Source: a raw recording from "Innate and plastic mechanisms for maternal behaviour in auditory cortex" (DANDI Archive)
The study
The authors imaged excitatory or inhibitory neurons in the auditory cortex of female mice during pure tones, recorded pup distress calls, or calls morphed to be faster or slower. They ask how much cortical sensitivity to pup calls is innate, and how pup experience and oxytocin shape it.

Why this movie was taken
It is one of many recordings, collected to compare responses before and after virgin females live with a mother and litter. NV28 began as a naive virgin, was co-housed and was tested for retrieval every 12 h; this session is 24 h after she first retrieved pups. Pup calls with changed intervals between syllables were played, but sound times are not stored. One grey panel shows a calcium indicator (type not recorded) in inhibitory neurons; cells brighten as calcium rises with firing. The clip is an excerpt (raw frames 209-442 of 820), 0 to 59.14 s, 232 frames about 0.26 s apart. A 3-frame running mean (0.8 s) and slight smoothing blur fast changes. Contrast is fixed within the clip; motion and bleaching are uncorrected. Scale is not recorded; the picture may be rotated or mirrored. The excerpt was not chosen for its content and may be uneventful.

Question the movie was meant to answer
Do inhibitory neurons change their calcium signal while tempo-morphed pup calls are played, and if so which cells and when?

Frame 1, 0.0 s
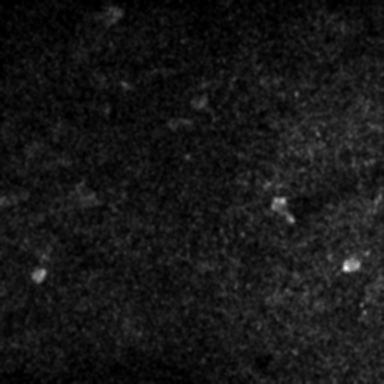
The inhibitory network of a female mouse's auditory cortex is under watch here: sparse GABA-releasing interneurons scattered among many unlabelled excitatory cells. In other work, sound reaches these interneurons through thalamic and local excitatory inputs. When they fire, voltage-gated channels admit calcium, the indicator brightens within fractions of a second, and pumps and buffers clear the calcium over about a second. Their GABA limits how strongly, and when, excitatory neighbours respond, so they could help set which syllable rhythms the cortex accepts as a pup call. Changing the intervals probes that tuning a day after this female first retrieved pups, when experience and oxytocin may have altered inhibition.

At the start, only three compact cell bodies stand out: two widely separated cells and a third with a short, thick extension, probably a proximal dendrite, though a neighbouring cell could look similar. Several other cells are barely above background, and the dim, grainy signal between them probably comes from fine dendrites and axons. The three may be firing, but one frame cannot separate activity from higher indicator expression, resting calcium or better focus. This frame therefore serves as a starting reference, not a silent baseline, since a call may already be playing.

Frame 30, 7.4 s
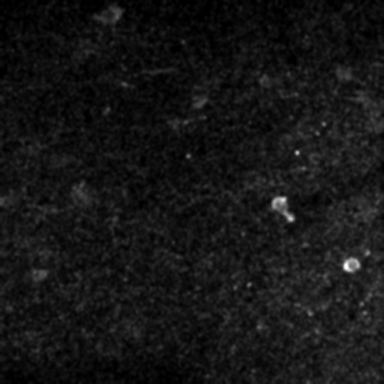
The interneuron far from the other two bright cells was probably ending a burst of firing as the clip began, and it fires again before this interval closes. Its calcium signal falls by about a third over the first 2 s and by more than half by 4 s, as expected when spiking slows and calcium is pumped out and buffered, so its starting brightness was not simply high expression. From about 5 s it climbs back almost to its starting level, holds there at 6.1-6.7 s, and fades again by 7.4 s.

The round cell is also active: its signal builds in steps to a peak near 5.6 s, about half higher than at the start, then eases. It peaks roughly half a second before the isolated cell, so a loosely shared input is possible, but two cells are weak evidence. The stalked cell stays fairly level after a small early gain, which argues against bleaching or a field-wide loss of focus, though a small local depth shift could still contribute.

The round and stalked cells show a bright rim around a dimmer centre, as expected when the indicator fills cytoplasm but is kept out of the nucleus. Small spots that come and go nearby may be axonal boutons or cut dendrites, but slight tissue movement could also reveal them. No population-wide rise appears, and without sound times none of these changes can be tied to a call.

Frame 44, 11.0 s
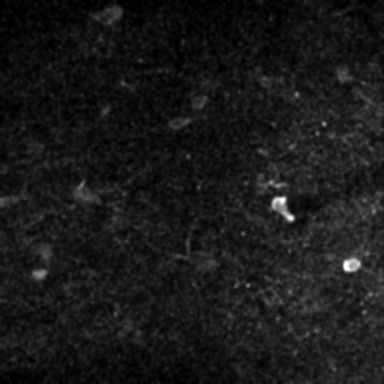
Several interneurons now raise their calcium together, a wider event than the loose overlap of two cells near 6 s. The stalked cell leads, its soma and extension brightening together from about 9 s and staying high. The isolated cell climbs again by 10.5-11 s, with a dim neighbour appearing beside it, and the round cell recovers from a small dip, mostly after 10.5 s, to become about as bright as it was near 5-6 s. The isolated cell's second return strengthens the reading that its signal tracks firing.

By 11 s, thin branches also emerge beside the stalked cell and in mid-field, near a faint soma. They are probably dendrites filling with calcium as spikes spread back into them or synapses drive them. Slight tissue movement could also bring fine branches into focus, but it explains less well the unequal, staggered rises in distant cells.

A common input is plausible: a call reaching the cortex, or a shift in arousal or movement. Without sound times these cannot be separated.

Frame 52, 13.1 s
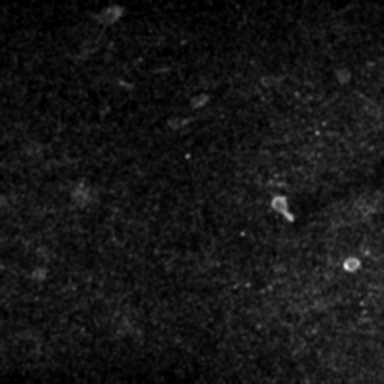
The shared bout of interneuron activity is ending, and calcium falls at different times in different cells. The stalked cell, which led the rise, has lost most of its gain by 11.8 s, and the isolated cell and its dim neighbour sink toward background by about 12.3 s. The round cell peaks at about 11.3 s and then declines gradually, more than half of its gain gone by 12.3 s and nearly all by 13.1 s, trailing the stalked cell by roughly half a second. In both bright cells the rim around the nucleus shows clearly again as the cytoplasmic signal falls. Declines over 1-2 s fit slowed firing while pumps and buffers clear calcium; the round cell probably received its input later, since it also rose later.

The thin branches beside the stalked cell and in mid-field fade too, while a beaded process near the round cell shows at 11.8-12.3 s and then dims, perhaps its own neurite. However, other fine processes and a small spot sharpen as these vanish, so a slight depth shift probably contributes. The rise and fall resemble a transient response, but its trigger remains unknown.

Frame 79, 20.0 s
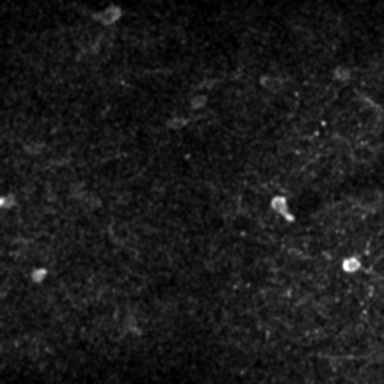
A second shared bout of interneuron firing probably starts between 19.5 and 20.0 s, after several seconds in which single cells were active out of step. First a soma beyond the stalked cell, barely visible before, brightens about threefold near 15-16 s with a process attached and fades over the next 2 s. Then the isolated cell builds to a peak at about 18.4 s and nearly loses it by 19.5 s. Neither event recruits the stalked cell, which stays near its resting level, or the round cell, which drifts slightly lower as if calcium is still being cleared. A quick rise followed by a slower fall fits bursts of spikes, though fine processes sharpen at 15 s too, so a small depth shift may add to the first.

The bout itself is much more synchronous. The round cell, the stalked cell and a cell at the edge of the field, which lights up abruptly, begin to rise within about a third of a second of one another, and the isolated cell climbs again with them. Calcium entering faster than pumps remove it would give this quick rise.

Fine processes around the round cell and beyond emerge together, probably neurites carrying the same activity. Several dim mid-field cells barely change, suggesting selective recruitment. The bout begins roughly 10 s after the first, compatible with repeated calls or with fluctuating arousal; two bouts cannot establish a rhythm.

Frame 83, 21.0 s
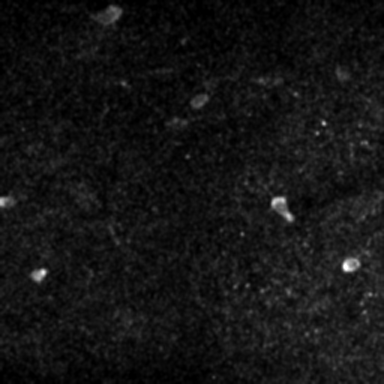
The second bout peaks and then eases, each interneuron on its own schedule. The round cell is brightest at 20.0-20.2 s, then dims and shows its nucleus clearly again. The edge cell peaks at 20.2 s and fades. The stalked cell keeps gaining until 20.5 s before losing about a fifth of its signal, so it was still loading calcium when the round cell had begun to clear it. The isolated cell brightens furthest after the start, peaks at the same time as the stalked cell, and is only beginning to dim at 21.0 s; it probably fired longer or was recruited slightly later.

The fine processes around the round cell and the diffuse signal between cells fade together, as expected if neurite activity falls. But the imaged depth has probably shifted a little too: the uppermost cell looks broader, a dim cell's outline flattens into a streak, and a mid-field oval soma sharpens. That soma's slight gain is therefore not secure evidence of recruitment. A thin process opposite the stalk shows briefly at 20.5-20.7 s, probably another dendrite of that cell, either passing through focus or filling with calcium at its soma's peak.

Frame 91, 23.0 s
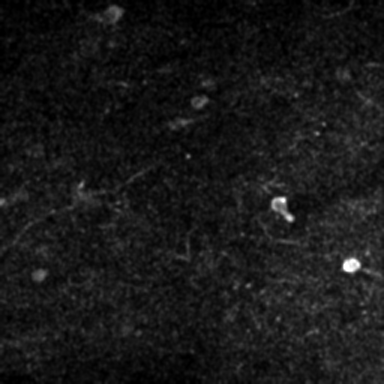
The second bout runs down, and then some of the interneurons are driven again, so the network is recruited in a new combination. The isolated cell, last to hold its signal, falls steadily from 21.2 s to a dim disc by about 22 s, and the edge cell fades with it, as expected when spiking slows and pumps clear calcium. The round cell also dims, then climbs from 22.3 s and jumps by 23.0 s until its nucleus no longer stands out, while a process appears beside it, probably its own neurite. The stalked cell brightens modestly; the isolated and edge cells do not join.

Branches near the stalked cell and a long, thin process passing a faint soma emerge from 22.8 s, recalling those at 11 s. They may be dendrites filling with calcium, but so many sharpening together also suggests a depth shift, perhaps from movement. Coming only about 3 s after the last rise, this event weakens any 10 s rhythm.

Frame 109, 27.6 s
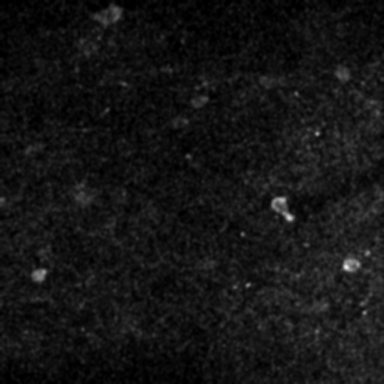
The rise that began near 23 s grows into the broadest bout of interneuron activity so far, then subsides. By 23.8 s the round cell's calcium has climbed until its nucleus is masked and its display saturates, hiding the true peak. The elongated mid-field soma, the faint soma among the long processes and a previously indistinct soma below mid-field brighten with it, and the edge cell roughly doubles by about 24 s, so recruitment is wider than the previous note suggested.

The round cell then drops quickly through 25.3 s and more slowly to 26.9 s, its rim reappearing, as expected when firing slows and calcium is cleared. The stalked cell instead holds its raised level until about 25.3 s and only then declines, so it probably kept firing, at a more modest rate, while the round cell fell silent. Most fine processes fade by 25.3 s, consistent with falling neurite activity, though a small depth shift may contribute.

The isolated cell runs out of step, becoming modestly brighter by 27.6 s while others quieten. It may receive different or later input, but a local focus change remains possible.

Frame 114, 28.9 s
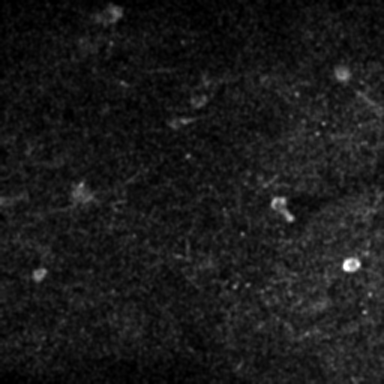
Some interneurons are entering another bout of firing, little more than a second after the last one settled, while the isolated cell again runs the other way. The dim soma beyond the stalked cell leads: its signal rises from about 27.9 s, is nearly doubled by 28.4-28.7 s and a process shows beside it. The faint soma among the long processes brightens over the same time. The round cell's calcium changes little until about 28.4 s, then climbs quickly to 28.9 s. Its cytoplasmic rim brightens around a nucleus that stays darker, so this is more likely renewed calcium entry than blur from focus. The isolated cell peaks at 28.2 s and then dims by about a third, as if its drive had lapsed and calcium were being cleared.

Fine branches beside the stalked cell and near the dim somata reappear from 27.9-28.2 s, before the round cell's main rise. They could be dendrites receiving early synaptic input. However, the stalk changes outline without the cell brightening and some small spots fade, so a small depth shift may contribute. Animal movement could cause both the shift and the firing.

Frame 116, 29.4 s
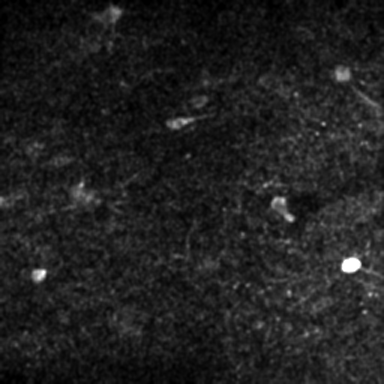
The bout now spreads and strengthens, with several interneurons taking in calcium faster than they clear it. The round cell's cytoplasm brightens until only a small dark nuclear remnant is left at 29.2 s. By 29.4 s the display saturates, hiding the peak, and a process emerges from the cell, probably its own neurite carrying the same activity. The elongated mid-field soma and its tapering process also brighten, mostly between 29.2 and 29.4 s, while the isolated cell climbs over the whole interval. That cell is therefore not consistently out of step, as the last two notes implied: here it joins within about half a second of the round cell.

The stalked cell stays flat or dims slightly, so recruitment is again selective. Its blurring outline and faint patches appearing near other somata suggest some depth shift, but that poorly explains strong gains in widely separated cells. Shared excitation from sound, arousal or movement is plausible; frame averaging blurs the exact onset order.

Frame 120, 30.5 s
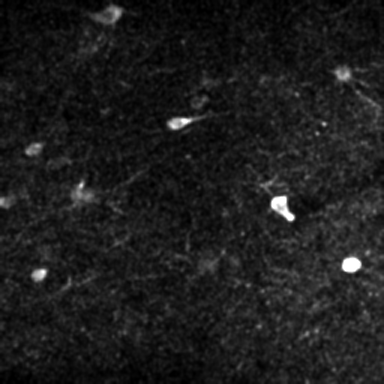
The bout now recruits the stalked interneuron, which was late rather than left out as the last note suggested. Its calcium barely changes until 29.7 s, jumps by 30.0 s and keeps climbing to 30.5 s, with soma and extension rising together until much of the cell saturates the display. Calcium is probably entering during a burst of spikes faster than pumps can remove it. The roughly one-second lag behind the round cell could reflect later synaptic input, a higher firing threshold or release from inhibition by other interneurons.

Most other visible cells peak just before it. The elongated soma and the isolated cell brighten until about 30.0 s and then ease, and the edge cell nearly doubles by the same moment. A formerly indistinct cell nearer the edge cell emerges from 29.7 s and fades by 30.5 s, so its burst was very brief. This is the most widely shared rise so far. The round cell stays saturated, hiding its course, though its process fades.

Branches beside the stalked cell sharpen, perhaps dendrites filling with calcium. Changing outlines elsewhere suggest a small depth shift too, but the stalked cell's large gain within a nearly constant outline favours activity.

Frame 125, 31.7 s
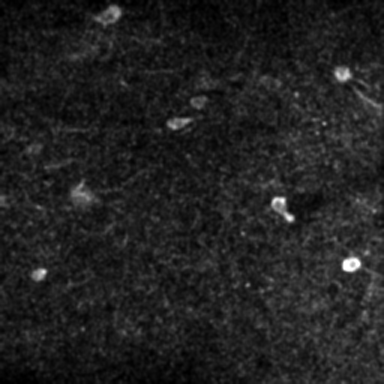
The bout is ending, and most recruited interneurons now clear calcium faster than they take it in, though not together. The elongated soma and the recently emerged cell near the edge cell drop first, mostly by 31.0 s. The stalked cell falls steadily from about 30.7 s, so its late burst was brief. The round cell stays saturated until 31.0 s, then shows a dark nucleus again by 31.2-31.5 s. Its decline may have begun earlier, hidden by saturation, but it remains the brightest, probably after stronger or longer firing.

The isolated cell dims only slightly, so it may still be firing weakly. The branches beside the stalked cell and the faint soma below mid-field fade with the bout, as expected if dendritic and somatic calcium fall.

The dim soma beyond the stalked cell brightens slightly by 31.7 s. Its process, and a soma beside the elongated cell, sharpen too, so a depth shift could explain this as well as new activity.

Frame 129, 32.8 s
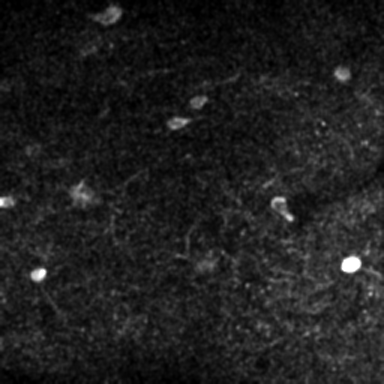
The ending bout gives way to another burst of firing before the round cell has returned to rest, and a different set of interneurons is recruited. The round cell's calcium turns upward by 32.0 s and hides its nucleus by 32.3 s, where saturation conceals the peak. The isolated cell brightens from about 32.0 s and the edge cell climbs almost fourfold between 31.7 and 32.8 s. These three also rose within about half a second of one another near 20 s and near 29-30 s, so they may share an input, though in the second case nearly every visible cell rose too.

The stalked cell keeps clearing calcium and its nucleus stands out, so it is not part of this burst so far. The elongated soma barely changes.

Processes beside the round and isolated cells, and the signal among fine neurites near the round cell, strengthen together, probably neurite calcium. The dim soma beyond the stalked cell, brightest at the start of this interval after climbing for about 4 s, fades by about a third and its process disappears. Slowed firing and calcium clearance would do this; the blurred soma below mid-field reappears at the same time, so a small depth shift may contribute.

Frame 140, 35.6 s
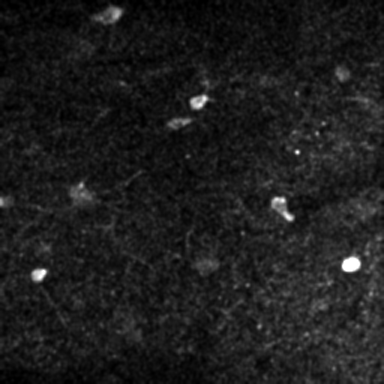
The burst is being handed on: some interneurons clear calcium while others are recruited late. The stalked cell stops declining by 33.3 s, and its soma and extension then brighten to about 35.1 s before easing. It again joins more than a second after the round cell, as near 30 s, perhaps through weaker or delayed drive. The edge cell fades early, the elongated soma more gradually. The round cell stays saturated, hiding its course but implying sustained firing or strong calcium loading.

The soma beside the elongated cell dims until about 33.8 s, recovers slowly, then jumps between 35.1 and 35.6 s, its clearest rise so far, probably a burst of spikes.

A depth shift occurs in that same half second: a long, curved process fades and the isolated cell's thin process returns, as seen at 32.8 s. That makes the isolated cell's dip and recovery uncertain, and weakens my earlier reading of its process as neurite calcium. The soma's jump survives better, because it now far exceeds its 32.8 s brightness while its neighbour dims.

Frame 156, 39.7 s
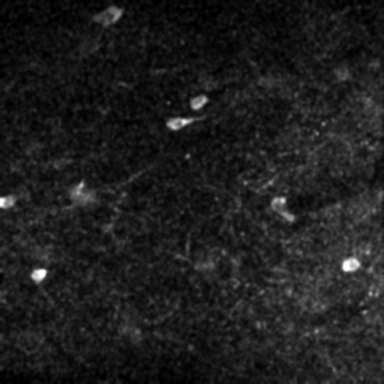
The long burst winds down and a new one begins, with firing passing between different interneurons. The round cell leaves saturation by 36.4 s, its dark nucleus reappears, and its calcium falls until about 38.4 s, fast then slow, as expected when spiking lapses and pumps and buffers catch up. The soma beside the elongated cell stays bright to about 37.6 s, then fades over the next 2 s, so its burst was brief. While the round cell falls, the edge cell doubles to a peak near 36.9 s and the elongated soma brightens with its tapering process to about 37.1 s; both dim by 38.9 s.

Between 38.9 and 39.7 s the round, edge and elongated cells rise together. The stalked cell keeps easing down and the isolated cell stays bright throughout, so recruitment is again selective. The edge and round cells have now risen together several times, but the edge cell's rise at 36-37 s ran against the round cell's fall. They may share some input, yet the edge cell must also have drive of its own, perhaps in common with the elongated cell.

Branches near the stalked cell and in mid-field reappear with the last rise, while the dim soma beyond the stalked cell fades. Neurite calcium and a small depth shift may both contribute, which leaves the elongated cell's gain less secure.

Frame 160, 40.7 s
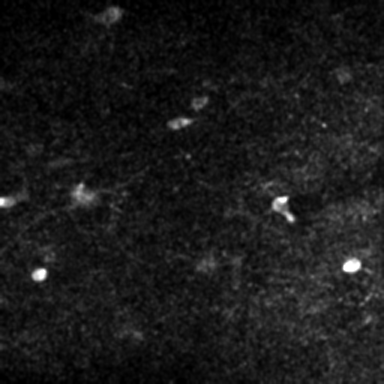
The new bout recruits the stalked interneuron late, while the round cell loads more calcium. The round cell's nucleus is still discernible at 39.9 s but gone by 40.2 s, when saturation hides the peak and a short process appears beside the cell. The stalked cell then climbs, mostly from 40.2 to 40.7 s, in its soma and the tip of its extension. It was therefore delayed rather than left out, as I suggested last time. This is the third time it has followed the round cell by about 1-2 s, as near 30 and 34 s, which hints at a slower or weaker input. The order is not fixed, however: it led near 9 s and rose together with the round cell near 20 and 23 s.

The edge cell peaks at 40.2 s and is already falling at 40.7 s. The elongated soma dims from about 40.2 s, and its neighbour keeps fading, as expected if calcium clearance now exceeds entry. However, the isolated cell's process and a mid-field branch disappear while that cell stays bright, and the stalk's outline narrows. A depth shift probably adds to these losses and makes the size of the stalked cell's gain uncertain.

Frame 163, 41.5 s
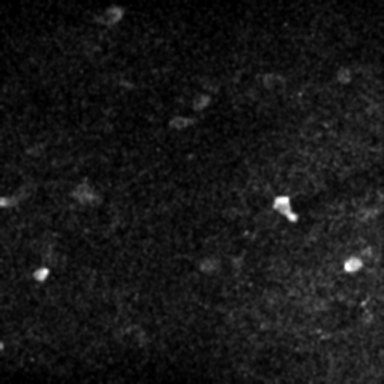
The bout is breaking up: the round cell now clears calcium faster than it takes it in, while the stalked interneuron, recruited late, is still loading. The round cell leaves saturation by 41.0 s and dims further through 41.5 s, its centre turning slightly greyer. The edge cell loses half its signal, so this early-recruited pair declines together. The stalked cell gains about a quarter more signal by 41.5 s and its outline fills, suggesting that continued firing still brings calcium in faster than it is cleared.

The elongated soma loses most of its signal by 41.2 s, continuing its earlier fall, and the faint soma among the long processes halves, mostly after 41.2 s. Slowed firing fits both, but the tissue also slides sideways here by about a tenth of a soma's width, the first clear displacement of the clip. The isolated cell dims and changes outline, branches beside the stalked cell disappear, and a faint ring-shaped soma and a small patch beside the round cell emerge. These dim newcomers are probably entering the imaged plane rather than being recruited, and the same displacement makes the exact size of the stalked cell's gain uncertain.

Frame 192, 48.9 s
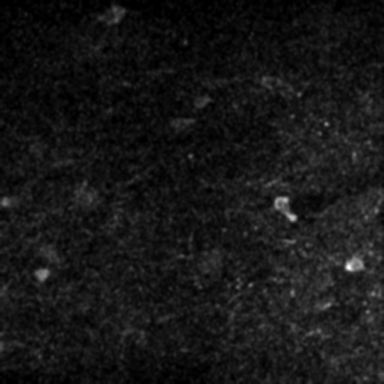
The stalked cell completes its late burst, and then the interneurons settle into a quieter phase with no new shared bout evident. Its calcium keeps rising to about 42.2 s, when soma and extension saturate much of the display and it is as bright as at any time in the clip; it then falls, and its nucleus shows by 46.3 s. A soma beyond it brightens more than twofold at 41.7-42.2 s and drops within half a second, perhaps a brief burst, perhaps a passage through focus. The isolated and edge cells drop to low levels, as expected if their spiking lapsed and pumps caught up, and the edge cell recovers a little near 46.6 s. The round cell dips by 42.2 s and looks fuller again at 43.3-44.0 s, but the tissue is most displaced then, so this cannot be called a burst.

The near-disappearance of cells at 44.5-45.1 s is movement: the tissue slips sideways and back, distant somata fade together, the stalked cell's outline breaks up, and most return by 46.3 s. Afterwards the field stays shifted by about a tenth of a soma's width, so a slightly different plane may add to the apparent quiet. By 48.9 s fine processes and spots sharpen while the stalked cell's soma gains little, so at least here displacement can reveal branches without firing.

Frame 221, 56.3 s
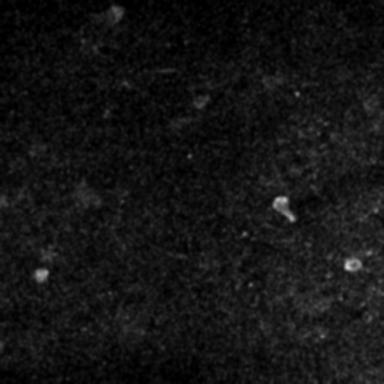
The interneurons stay in the quiet phase, with no shared bout like those between 20 and 41 s. The stalked and round cells stay dim and fluctuate without a large rise, as expected if sparse firing adds little calcium beyond what pumps clear. Their persistent rims probably reflect resting calcium and high indicator expression more than sustained spiking. The isolated cell is the exception: it brightens in several bumps, near 49.7, 51.7 and 54.8 s, the last nearly as bright as its peak near 20 s, and its dim neighbour is at its clearest around 53 s. These are probably bursts confined to one or two cells. The edge cell fades to a faint patch by 56.3 s.

The plane moves again at 54-55.6 s: the stalked cell thins, the round cell's nucleus blurs, and a process beside it and a diffuse soma nearby appear and then fade by 56.3 s. That makes the size of the isolated cell's last gain less secure, though its earlier bumps came while the other cells kept their outlines.

The lull shows that the earlier bouts were not a continuous rhythm, but whether calls stopped, responses adapted or arousal changed cannot be told without sound times.

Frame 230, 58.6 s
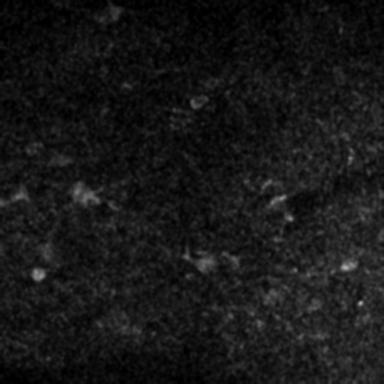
The imaged plane is probably sliding through the cortex here, so this interval says little about firing. From 57.3 s the stalked cell thins, then breaks into a streak beside the isolated tip of its extension, a loss of shape that calcium clearance alone would not cause, and the whole field slips sideways by about a tenth of a soma's width. The round cell keeps a clear nucleus until about 57.3 s, then flattens and dims as the nucleus disappears. Calcium loading hid it earlier by brightening the cell; here the plane is probably grazing cytoplasm above or below it.

Meanwhile, a mid-field soma with branching processes emerges from 57.9 s, the irregular soma near the edge cell brightens with its processes, and a process sharpens beside the edge cell while its soma gains little. These cells may also be firing, perhaps with arousal if the mouse moved, but entry into focus explains them more simply. The isolated cell fluctuates without a trend, suggesting uneven displacement. A branch beside the stalked cell like those seen near 11 and 23 s returns too, showing that displacement can reveal it; but in those bouts the somata kept their outlines, which they lose here, so dendritic calcium remains possible for them.

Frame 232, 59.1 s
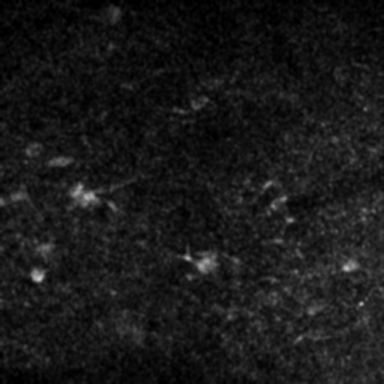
The irregular soma near the edge cell and the branched mid-field soma may be starting to fire as the clip ends, but continued movement through depth still explains much of their gain. Both brighten by more than half from 58.6 to 59.1 s. A long, thin process, probably a dendrite, emerges from the irregular soma at 59.1 s, while a flattened soma nearby sharpens and doubles its signal. Meanwhile the edge cell's outline softens, and the stalked cell remains a fragment beside its separate tip, as expected of a displaced plane. The isolated cell gains about a third, no more than its usual fluctuation, so a new shared bout is not established.

Over the clip, the best evidence for changing interneuron activity remains the round and stalked cells' large rises between about 19 and 41 s, when the tissue barely moved sideways and their outlines were kept. Recruitment was selective and often staggered, but without sound times it cannot be assigned to altered call tempo, arousal or movement, nor to this female's recent pup experience.

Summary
In auditory cortex, GABA-releasing interneurons help set when excitatory neighbours respond. Their firing admits calcium, which brightens the indicator until pumps and buffers clear it. Here a sparse set of interneurons fired in selective, often staggered bouts. The isolated cell's calcium fell over the first 4 s and rose again near 6 s, just after a rise in the round cell. A brief shared rise, led by the stalked cell, ran from about 9 to 12 s. Single cells then fired alone, a soma beyond the stalked cell near 15 s and the isolated cell near 18 s. Activity returned near 20 s in the round, stalked, isolated and edge cells together, and rises then recurred until about 42 s. The round cell was the most strongly loaded, saturating the display near 24, 29-31, 32-36 and 40 s. The stalked cell often joined later, most strongly near 30.5 and 42.2 s. From about 43 s the cells stayed mostly quiet, apart from bumps in the isolated cell. The tissue moved clearly near 41 s, near 44-45 s and after 57 s, when the stalked cell broke into fragments while other somata emerged, so the ending says little about firing.

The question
The movie answers this partly. Inhibitory neurons do change their calcium signal. The round cell, ringed by cytoplasm at 21.0 s, is saturated at 30.5 and 40.7 s. The stalked cell's large gain at 30.5 s within a nearly constant outline is strong evidence too. The isolated and edge cells rise at 20-21 s and again near 30 and 32 s, and the elongated soma rises near 30, 37 and 40 s. Between 9 and 40 s the tissue drifted sideways by only a few hundredths of a soma's width and the fine background pattern held, so large displacement does not explain these rises, though small depth shifts may alter their sizes. The 59.1 s frame is a warning that movement can mimic recruitment. Whether any rise occurred during a call, or depended on its tempo, cannot be answered without sound times.

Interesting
1. The stalked cell followed the round cell by about 1-2 s near 30, 34 and 40 s, but rose with it near 20 and 23 s and led at 9-11 s. It may receive weaker or delayed drive, or be released from inhibition, in some bouts only. Confidence is low. Motion-corrected, faster imaging with lag analysis across many trials would test it.

2. The edge cell tracked the isolated and elongated cells more closely than the round cell between 8 and 41 s (correlations about 0.8, 0.7 and 0.5). It rose with the round cell near 20, 23, 29-30, 32 and 39 s, but rose at 36-37 s while the round cell fell. The first three may share input or belong to one subtype; the elongated soma's single visible tapering process hints at a different class. Confidence is low, from one excerpt. Correlations across sessions, followed by staining for parvalbumin, somatostatin and VIP, would help.

3. Fine branches and the diffuse signal between cells brightened with most bouts before 41 s, without measurable sideways movement. They may be neurites sharing the activity, or small depth shifts may have revealed them. The clear displacements came later, as the last bout broke up and at the end, and may reflect body movement. In other work movement alters spiking in mouse auditory cortex (PMC6751373), so arousal or movement remains a rival to sound as the trigger. Pupil and body tracking, a calcium-insensitive marker and silent trials would separate these.

